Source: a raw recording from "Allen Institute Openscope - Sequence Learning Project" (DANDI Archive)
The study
Head-fixed mice on a running wheel passively watch three 2 s greyscale natural movie clips (A, B, C) before, during and after training on the fixed sequence A-B-C. Two-photon imaging of four visual cortical areas asks whether neurons come to predict a learned sequence, and whether this is common to several areas.

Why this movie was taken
One of many sessions, with clips and grey screen in random order, after 5 recorded training sessions. Awake female mouse 703102, 148 days old, Cux2-CreERT2;Camk2a-tTA;Ai93(TITL-GCaMP6f); primary visual cortex (V1), 265 µm deep. GCaMP6f in upper-layer excitatory neurons brightens when a cell fires. Left: fluorescence; right: same field as dF/F over each pixel's median in this clip, 0% black to 43% white; flickering speckle is noise. 142 frames over 59.32 s, about 0.42 s apart, each averaging 4 raw frames; single plane, smoothed, 1.21 µm per pixel. Running speed 0 throughout. Onsets (s): A 12.8, 14.8, 30.8, 38.8, 54.8; B 0.8, 2.8, 24.8, 26.8, 36.8; C -1.2, 18.8, 20.8, 42.8, 44.8, 48.8, 52.8; grey 4.8 to 10.8 (four in a row), 16.8, 22.8, 28.8, 32.8, 34.8, 40.8, 46.8, 50.8, 56.8, 58.8. The excerpt was not chosen for its content.

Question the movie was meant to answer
Which cells, if any, change in brightness, when, and is there any relation to the clips or grey screen?

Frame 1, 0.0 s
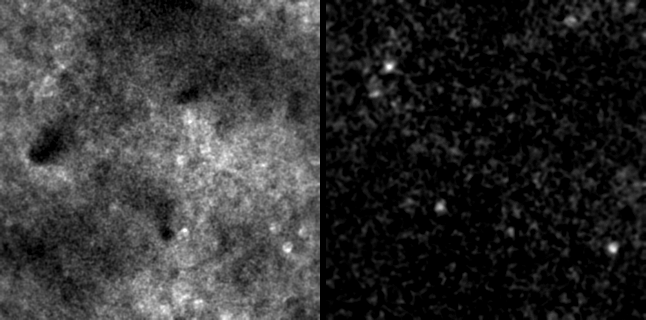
This is a plane of excitatory pyramidal neurons in upper-layer V1, most likely lower layer 2/3 at 265 µm, in an awake mouse that is sitting still. Visual input reaches these cells through the thalamus and layer 4, and they combine it with local recurrent input and feedback from higher areas. When a cell spikes, calcium enters through voltage-gated channels and binds GCaMP6f, which brightens quickly and fades over several hundred milliseconds, so each flash reports recent firing, probably a burst. The dark elongated gaps in the fluorescence are probably blood vessels, which carry no indicator, and the diffuse haze is largely labelled dendrites and axons. After training on A-B-C, the clips now come in random order, which separates responses to a clip's content from any effect of learned order.

The network is sparsely active, about 1.2 s into clip C. Three compact spots, soma-sized, stand well above their own median: one toward the upper left, one below and left of centre, and one at the lower right that is also bright in raw fluorescence. Weaker signals lie just below the first and near the upper edge. Most of the tissue is at baseline. These cells may be responding to C, but spontaneous firing fits equally well until C repeats at 18.8 s.

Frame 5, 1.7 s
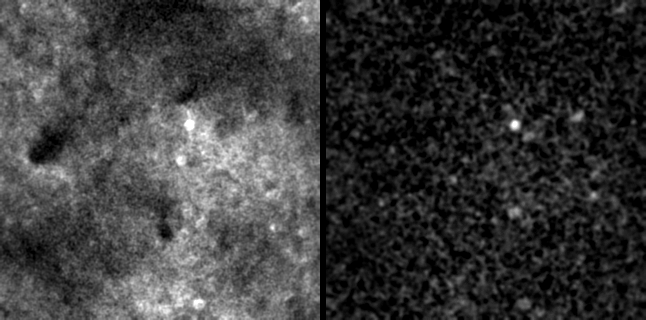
The active set turns over within about half a second, and one neuron then keeps firing across the change from clip C to B. The three cells that stood out at 0.0 s are at or near baseline by 0.4 s, so their bursts were brief. At 0.4 s a few other cells brighten weakly, while one near the centre, just below the small dark vessel gap, fires clearly.

That central cell switches on about 1.6 s into C and stays roughly 12 to 15% above its surroundings until 1.7 s, 0.9 s into B. GCaMP6f should mostly fade over such a time after a single burst, so the cell probably kept spiking into B. Its first rise came late in C, so B's onset cannot have started it. It could respond to features in both clips or be firing spontaneously; the B repeats from 2.8 s will help test this.

The background rises across the field by 1.7 s while the tissue stays in place and keeps its fine structure. Summed neuropil activity, or stray screen light, fits that better than a focus shift, and it explains most of the cell's apparent dip and second rise.

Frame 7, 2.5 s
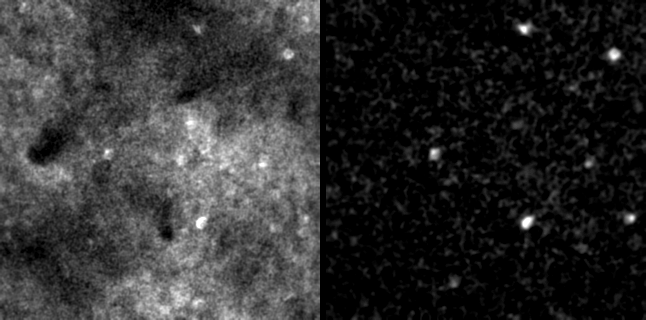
A new group of neurons fires late in clip B as the earlier active cell falls silent. The central neuron is back near baseline by 2.1 s, so its firing lasted only about a second and a half. By then, 1.3 s into B, a cell about 40 µm to the right of the lower vessel gap and one near the upper edge have begun to brighten, and both climb further by 2.5 s, suggesting that spiking continued. A cell right of centre instead peaks at 2.1 s and is already fading. Three more are clearly active only at 2.5 s: one at the upper right, one left of centre and one at the right edge.

These staggered, scattered bursts would fit cells tuned to different image features in the clip, but chance coactivity is also possible. If B's content drives them, they should fire again around 4.5 s, at the same point in the repeat.

The background falls as these cells brighten, so the earlier rise did not simply track local somatic firing.

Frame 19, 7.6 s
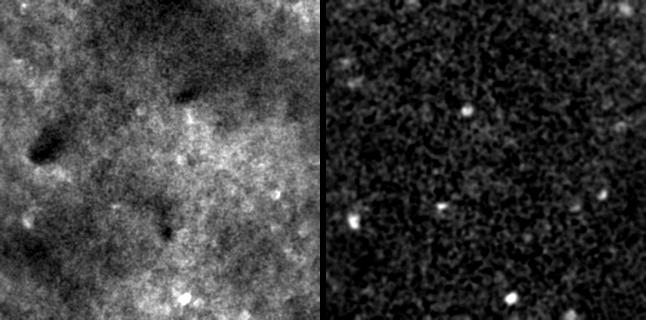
Two neurons fire again at the same point in the repeat of B, the first evidence here that clip content drives some of this activity. The cell near the upper edge and the one about 40 µm to the right of the lower vessel gap, which began brightening about 1.3 s into the first B, are both active at 4.2 s, 1.4 s into the second, after falling at 2.9 s and staying near baseline at 3.4 to 3.8 s. One repeat could still be chance, but the B clips at 24.8 and 26.8 s can test this. The upper-right cell is less tied to that moment: it is already bright at 3.4 s and stays bright through 4.6 s.

Just after grey begins, at 5.0 s, that cell's fading signal is nearly all that stands out, which fits loss of patterned drive and calcium clearance. V1 does not stay silent, however. A cell below the large left vessel fires at 6.3 s and has faded by 7.2 s, and by 7.6 s a different scattered set is active, including cells at the lower left and bottom. With no clip playing, this firing is probably spontaneous or internally driven.

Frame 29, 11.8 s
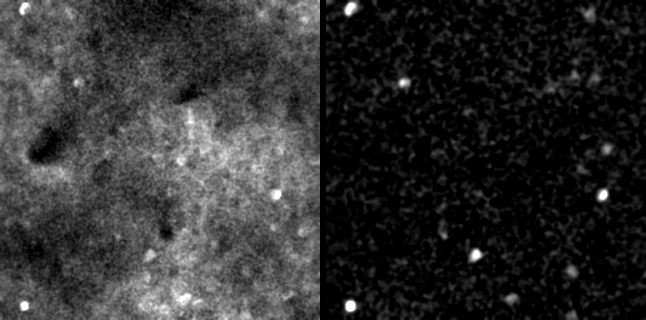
V1 keeps firing through the grey screen, and several neurons now stay active for seconds instead of giving brief bursts. The cell near the right edge is weakly active at 7.6 to 8.8 s, then bright from 9.7 through 11.8 s. The bottom-left corner cell is also active from 9.7 s on, and a lower-right cell fires for much of 8.8 to 10.9 s. GCaMP6f should largely fade within that time, so these cells probably kept spiking repeatedly.

Others are more transient. An upper-right cell peaks at 8.4 s and then fades, as expected from a burst followed by calcium clearance. A cell just below the lower vessel gap fires from 9.3 s, is quiet at 10.5 and 10.9 s, and fires harder at 11.4 s.

Because the screen is unchanged, clip content cannot pace these differing time courses. Recurrent or internally generated activity is the likely source, although the sustained cells might prefer uniform grey. If so, they should fall when A begins at 12.8 s and rise again in later grey periods.

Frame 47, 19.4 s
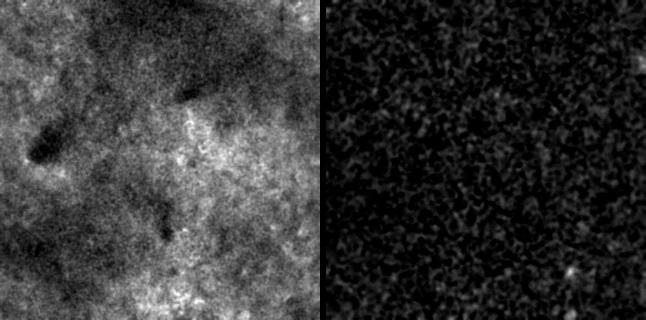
The network goes quiet around the start of clip A, but A's onset probably did not cause it. The sustained cells fade together from about 12.2 s and most are at or near baseline by 13.0 s, only 0.2 s into A, so their firing probably stopped during the last second of grey. Somata stay nearly silent through both A's; one cell left of the small central vessel gap is faintly bright about 0.7 s into each, at 13.5 and 15.6 s. The whole field also dims late in both clips, lowest about 1.6 s after each onset, without the tissue moving. That repeat suggests a clip-timed fall in neuropil activity, though stray screen light is possible. In other mouse V1 recordings, neuropil responds more reliably than cell bodies [PMC5519560].

At 17.7 to 18.1 s, about 1 s into grey, three different neurons in the right half fire together, and a lower-right cell follows strongly at 18.5 s. The three are silent by 19.4 s; the last is still fading 0.6 s into C, so C did not start it. That cell was among those active in the long grey, but the right-edge and bottom-left cells are not active here, which weakens the idea that they prefer grey. The cells seen at 0.0 s face their matched test in C near 20.0 s.

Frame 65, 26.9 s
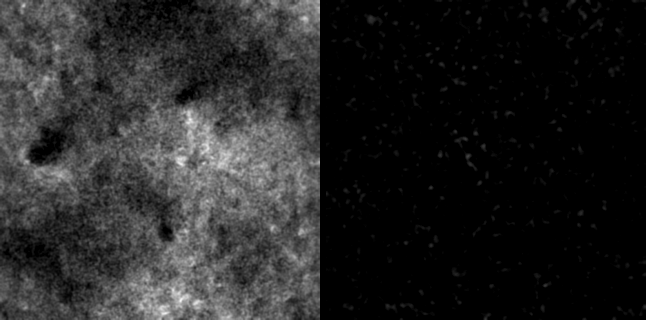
Two neurons fire at the same moments in both C clips, which makes a link to C's content likely. The cell just below the small central vessel gap fires at 20.6 and 22.7 s, 1.8 and 1.9 s into the two clips, and is the cell that rose 1.6 s into C at 0.4 s: three late-C responses out of three. An upper-left cell bursts at 20.2 and much harder at 22.3 s, 1.4 and 1.5 s into C, and is quiet in grey. It is not the upper-left cell seen at 0.0 s, which lies about 25 µm away and does not return; nor do the lower-left and lower-right cells do more than flicker.

In grey, the bottom-left corner cell fires strongly at 24.4 s. It is still bright at 25.7 s, 0.9 s into B, so grey alone does not hold it on; internally driven firing fits better. Three right-hand cells join at 25.7 s.

The earlier B responders stay at baseline at 26.1 and 26.5 s, so they did not fire reliably. At 26.9 s all cells are near baseline and the field dims, as it also did at the B onsets of 0.8 and 2.8 s. With no tissue movement, this dip is probably timed by the clip.

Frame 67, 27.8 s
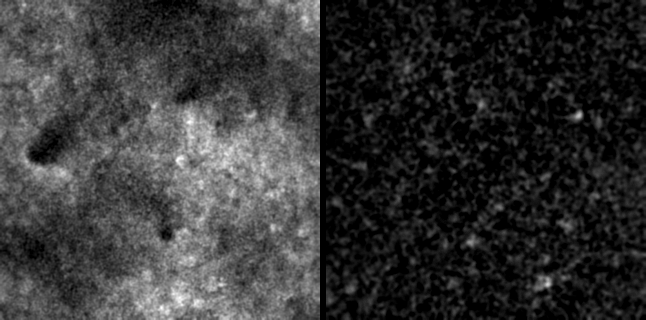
A few neurons begin firing early in the second of two back-to-back B clips, and two of them did so in earlier B's. By 27.3 s, 0.5 s into B, three separate cells in the right half have brightened: one to the right of the small central vessel gap, one farther down toward the right edge, and one at the lower right. The first and last are still bright at 27.8 s, which could be continued spiking or slow GCaMP6f decay; the middle one is fading, so its burst was probably brief. The first cell also fired at 25.7 s, 0.9 s into the previous B, and the middle one was weakly active at 25.2 to 25.7 s. Both brightened weakly at 1.7 s, 0.9 s into the first B, but not in the second. The match in three of four B's favours a response to B's opening images, though the signals are small.

At 27.8 s, a cell to the left of the lower vessel gap is weakly active. It lies about 70 µm from the earlier B responder, so it is a different cell.

The field regains its brightness within one frame while the tissue stays in place and keeps its structure. It also brightened after earlier B onsets, so a clip-timed neuropil signal, or screen light, fits better than a focus shift.

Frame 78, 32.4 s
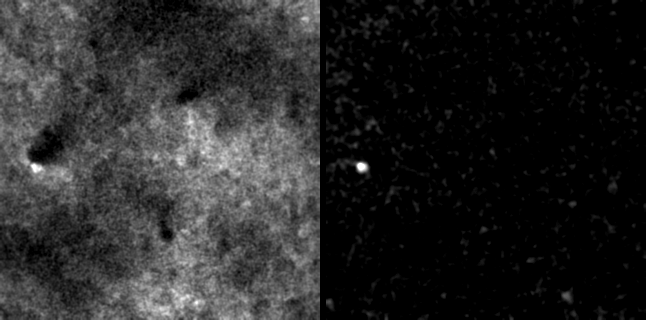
Firing passes between small sets of V1 neurons as clip B gives way to grey and then A, with only a partial match to clip content. At 28.2 s, 1.4 s into B, three right-hand cells and one in the upper left brighten; the last also did so 1.3 s into the previous B. The earlier B responders near the upper edge and right of the lower vessel gap show no clear return by 28.6 s, when a lower-right cell stands out. Activity is sparse by 29.4 s, then an upper-left neuron fires strongly at 30.3 and 30.7 s, late in grey.

The bottom-left corner cell joins at 30.7 s, just before A, and has nearly faded by 31.6 s. Having now fired late in several grey periods, it may have a slow grey preference after all, though its signal outlasted grey at 25.7 s.

During A, a neuron below the large left vessel is weakly active at 31.1 to 31.6 s; a neighbour nearer the vessel fires much harder at 32.4 s, probably a strong burst. Neither stood out at matching moments in the earlier A's, which argues against reliable A drive. The field again dims late in A, as in the two earlier A's, which strengthens the case for a clip-timed background signal.

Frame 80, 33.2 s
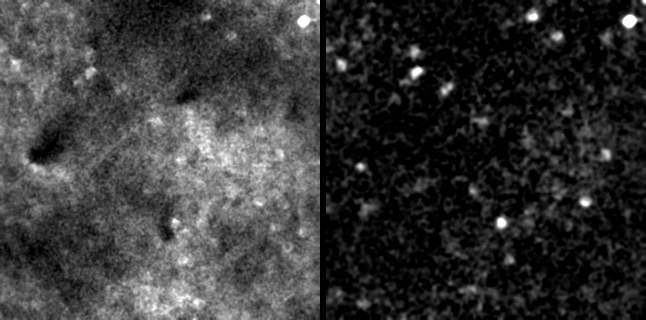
Firing spreads from a few V1 neurons to a dozen or more scattered ones as clip A gives way to grey, perhaps an offset response. At 32.8 s, just as grey begins, the cell below the large left vessel is still bright and an upper-left cell has switched on, so this firing may have started in late A. By 33.2 s the first has largely faded, while cells near the upper-right corner, beside the lower vessel gap, along the upper edge and toward the right edge are newly bright.

A delay of about 0.4 s fits cortical drive from the image change plus GCaMP6f's rise, but spontaneous coactivity is also possible. Only sparse firing followed B to grey at 29.4 s. After the earlier A-to-grey change at 16.8 s, three cells fired about 0.9 s later, and only the one toward the right edge is active again now, so any offset response is partial; A-to-grey changes at 40.8 and 56.8 s offer further tests.

A thin process, probably a neurite, appears, the background rises and the fine tissue pattern matches least well here, so a small focus shift may contribute, though probably not to the strongest flashes.

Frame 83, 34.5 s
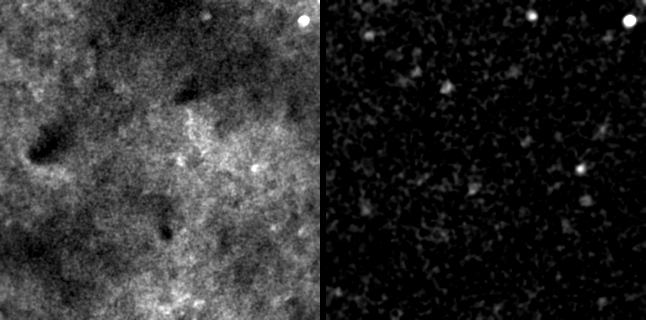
The burst after the A-to-grey change decays in most neurons within about a second, while a few keep firing. The cell beside the lower vessel gap stays bright at 33.7 s, weakens by 34.1 s and is gone by 34.5 s, and most of the upper-left group fades similarly, as expected when spiking stops and calcium clears from GCaMP6f. The upper-right corner and upper-edge cells remain bright at 34.5 s, 1.7 s into grey, so they probably kept spiking. A separate neuron right of centre switches on strongly at 34.1 s, too late for a simple offset response; recurrent or spontaneous activity fits better.

The thin process and raised background vanish by 33.7 s while the strongest cells persist, so a brief focus shift cannot account for their firing.

The upper-edge and lower-vessel cells are not the earlier B responders, which lie about 20 and 30 µm away and stay at baseline here. This burst therefore leaves the case for those cells' B selectivity untouched, and gives no sign that they fire in place of B after A.

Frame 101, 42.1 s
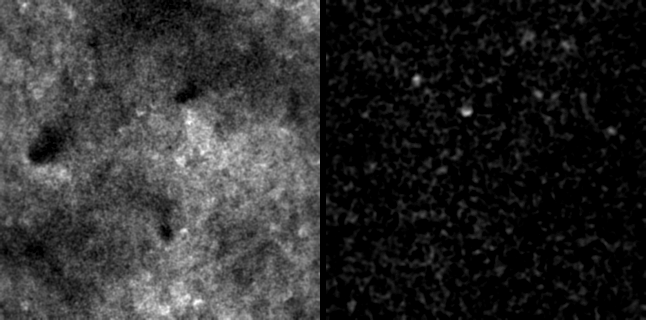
A V1 neuron fires strongly in grey and again early in clip B, while an earlier B responder returns late in the same clip. At 35.8 s, 1 s into the second grey, a cell toward the right edge and one just beyond the large left vessel are bright, while the upper-right corner cell has faded. A thin process runs from the right-hand soma, probably a proximal dendrite filled with calcium as spikes spread back into it.

That soma is fading by 37.0 s, bursts again at 37.4 s, 0.6 s into B, and declines through 38.3 s. It was also active early in three other B's, so B may add to its spontaneous firing. Its neighbour, which fired at 34.1 to 34.5 s, is bright at 38.3 s.

The B responder right of the lower vessel gap rises at 38.3 s and is clear at 38.7 s, 1.5 to 1.9 s into B, as in the first two B's. It has now fired late in three of five B's and little elsewhere, good evidence for unreliable content drive. Its upper-edge partner is faint at best.

Firing is sparse at 39.5 and 40.4 s, in A, and the field again dims late in the clip. By 42.1 s, 1.3 s into grey, only a few cells are active, none from the burst at 33.2 s, so that response to A's end did not repeat.

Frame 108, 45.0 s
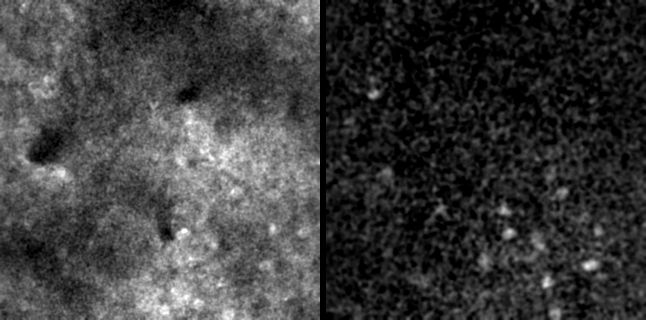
One V1 neuron fires very strongly during clip C, and the two cells tied to C earlier fire again on schedule. The cell beside the lower vessel gap is not active at 43.3 s but is bright from 43.8 to 44.6 s (1.0 to 1.8 s into C) and nearly fades by 45.0 s, probably a sustained burst followed by calcium clearance. It is not the neighbour that fired after A at 33.2 s, about 15 µm away, nor the B responder about 30 µm away. It did not stand out at matching points in earlier C's, so it may have become more excitable. Fainter neighbours brighten by 44.6 s, perhaps through shared input.

The upper-left cell that fired 1.4 to 1.5 s into the last two C's does so again at 44.2 s, though more weakly, and the central cell fires at 44.6 s, again 1.8 s into C. Repeats this well timed are hard to explain by chance. The bottom-left corner cell also fires at 44.2 s, weakening its proposed grey preference.

A lower-right cell fires at 42.9 to 43.3 and at 45.0 s, early in two successive C's, although it did not do so in earlier ones. At 45.0 s several other cells are weakly active as the whole background rises, while the tissue stays in place.

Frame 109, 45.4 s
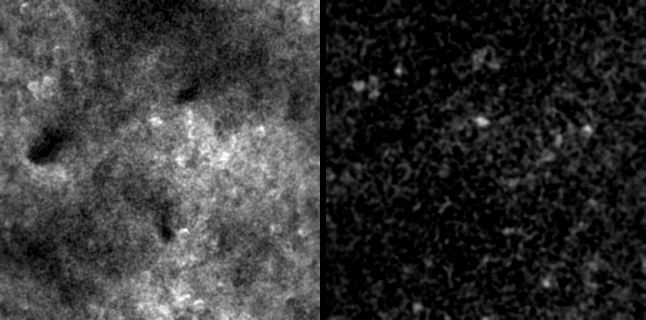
Weak activity shifts from the lower right to other cells early in this C clip, with no sign that the tissue moved. Several faint lower-right spots seen at 45.0 s weaken or disappear in one 0.4 s step. GCaMP6f can lose much of its signal in that time, and the background falls slightly too. The field is not displaced and its fine structure matches as well as usual, so brief, weak firing fits better than a focus shift. The lower-right cell that was active just after two C onsets is among those that fade, so its early-C firing remains a candidate response.

By 45.4 s, 0.6 s into C, the active cells lie elsewhere: one just below and left of the small central vessel gap, one toward the right edge, and several weak ones in the upper left. They may be firing to C's early images, but the first did not stand out at 19.4 s, the matching moment, and the second last fired strongly around 18 s, in grey. The upper-left cell that fired late in the three preceding C's is not yet active. The others near it are separate neurons, so their changing membership does not count against its reliability.

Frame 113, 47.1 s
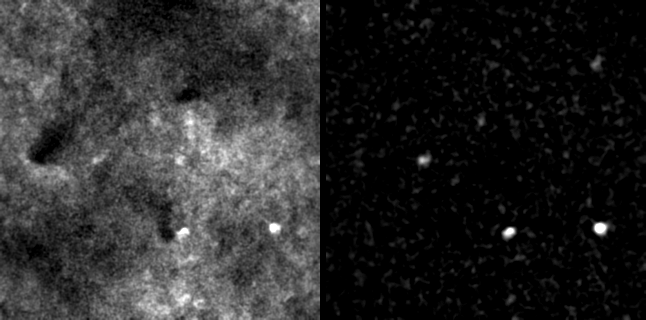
About ten scattered V1 neurons fire together late in this C clip, including one beside the lower vessel gap that repeats its burst from the preceding C. That cell is near baseline at 45.4 s, very bright by 45.9 s (1.1 s into C) and stays so through 47.1 s, having also switched on by 1.0 s in the preceding C. A neighbour just below brightens by 46.3 s, with a fainter one to the side, again suggesting shared local input. Because this cell was quiet in the earlier C's, a temporary rise in its excitability could also explain two nearby bursts; C at 48.8 s tests this near 50.2 s.

The central cell is the steadier sign that content times firing. It is active at 46.7 s, 1.9 s into C, and has now fired 1.6 to 1.9 s into all five C's. The upper-left C cell, however, stays weak here, so its response can fail.

A neuron beyond the large left vessel gives a very strong burst at 45.9 s and is still active at 47.1 s. A bottom-edge cell flashes at 45.9 s. Another at the lower right starts at 46.3 s and is still bright at 47.1 s, so grey onset did not trigger it. Most other cells have faded by then.

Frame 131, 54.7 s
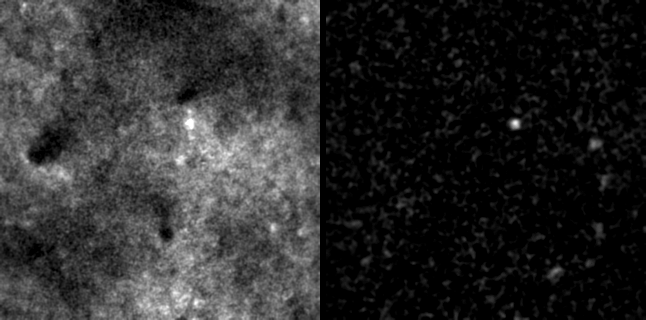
Several V1 neurons fire at fixed points in the last two C clips, and the central cell now has the best evidence of clip-timed firing. It fires weakly at 50.5 s and strongly at 54.7 s, 1.7 and 1.9 s into C, so it has responded late in all seven C's, whether grey, B or C came before. The upper-left C cell fires at 50.1 to 50.5 s and weakly at 53.9 to 54.3 s, making five of seven. In mouse V1, cells typically respond to natural movies in sparse, precisely timed episodes of variable strength [PMC8397750], as these do.

The cell beside the lower vessel gap is faintly active at 50.1 s, 1.3 s into C, and silent at the same point of the next. Its two strong bursts therefore fit temporary excitability, perhaps acting on a weak C response.

A bottom-edge cell fires at 49.6 and 53.4 s, 0.6 to 0.8 s into both C's, close to its timing at 45.9 s. The lower-right early-C cell bursts at 49.2 s and is weaker at 53.0 to 53.4 s, its fourth C in a row. Two right-side cells are active late in both clips; one is the neuron bright at 47.1 s. Different cells may prefer different images within C. Grey is nearly silent at 48.4 and 52.2 s.

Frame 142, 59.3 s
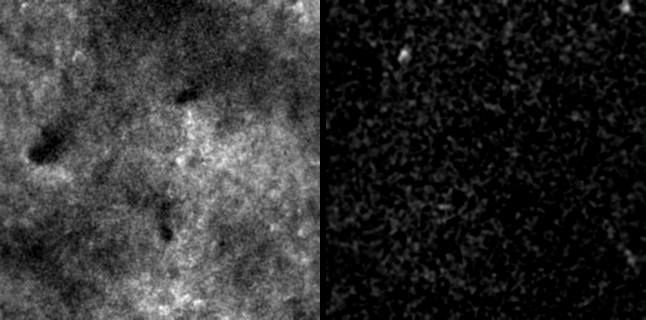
V1 is mostly quiet during clip A, then a small group fires as A gives way to grey, without repeating the burst at 33.2 s. At 55.1 s, 0.3 s into A, the neuron beyond the large left vessel fires, while the late-C cells are fading. By 56.4 s only one cell near the right edge stands out. The field dims late in A for the fifth time in five, with no tissue movement, so this background signal is timed by the clip; whether it is neuropil or stray screen light cannot be told here.

By 56.8 s, at the change to grey, a bottom-edge neuron is already bright, and a few right-side cells are weakly active by 57.2 s. Its early rise may belong to the end of A. None of the strongest cells from 33.2 s returns, so no reliable offset response appears. The bottom-edge cell holds through 57.6 s and nearly fades by 58.5 s. It lies over 100 µm from the bottom-edge cell seen in C and was active in grey at 7.6 and 12.2 s.

At 59.3 s, upper-left and upper-right corner cells fire although grey simply followed grey, so this is probably spontaneous. Overall, sparse, shifting activity dominates, but a few cells, above all the central one late in C, fire at repeatable points in a clip.

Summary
Upper-layer V1 pyramidal neurons combine visual input with local and feedback input. When they spike, calcium entry brightens GCaMP6f, so the flashes report recent firing. In this still, awake mouse, a few scattered neurons fired at a time and membership kept changing, often within a second. During the long grey period, firing built up to several strongly active cells at 11.8 s, then stopped by about 13.0 s. More than ten cells fired just after A gave way to grey at 33.2 s, and about ten late in C at 45.9 s. Within this shifting activity a few cells kept to a clip. One just below the central vessel gap fired 1.6 to 1.9 s into all seven C's (0.4, 20.6, 22.7, 44.6, 46.7, 50.5, 54.7 s), and an upper-left cell fired around 1.1 to 1.7 s into five of them. Activity was sparse again at 59.3 s.

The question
The movie answers this partly. Clips are not needed for firing: five cells were strongly active in grey at 11.8 s, and two fired in grey at 59.3 s. Some cells nevertheless follow clip content. The central cell is the clearest case; outside late C it fired clearly only in the first second of the B after the first C. A cell right of the lower vessel gap fired late in three of five B's (2.5, 4.2, 38.7 s). More cells repeated at a fixed moment of C or B than reshuffled clip labels would give; for A the excess is marginal. The whole field also dimmed late in all five A's and dipped, then brightened, after each B onset, by about 2 to 5%, without tissue movement. This could be visually driven neuropil [PMC5519560] or stray screen light; similar changes occur in other recordings of this dataset, which does not separate the two. Most cells are unreliable and repeats are few. The excerpt contains no A-to-B or B-to-C transition, so it cannot test responses to the trained order.

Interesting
First, the central cell marks one moment of C whether grey, B or C came before, so the preceding clip does not gate it. A response to late-C images is likely, and V1 cells elsewhere respond to movies in similarly sparse, timed episodes [PMC8397750]. I am confident of the timing, less so of the image feature. Presenting the late part of C alone, with eye tracking, would test it.

Second, the neuron beside the lower vessel gap burst strongly in two successive C's (43.8 to 44.6 and 45.9 to 47.1 s), faintly in the next (50.1 s) and not in the first three or the last. It may have become temporarily more excitable, or followed where the eyes were looking. My confidence is moderate that its response is unreliable, low for the cause. Repeat trials with eye tracking would separate these.

Third, the burst at 33.2 s came when trained order would predict B, but the early B responders were not in it, and its strongest cells stayed silent after the other A-to-grey changes; only one clear participant had fired after the change at 16.8 s. Spontaneous coactivity or a rare offset response therefore fits better than a prediction of B. My confidence is moderate. Compare A-to-grey, B-to-grey and C-to-grey trials before and after training.

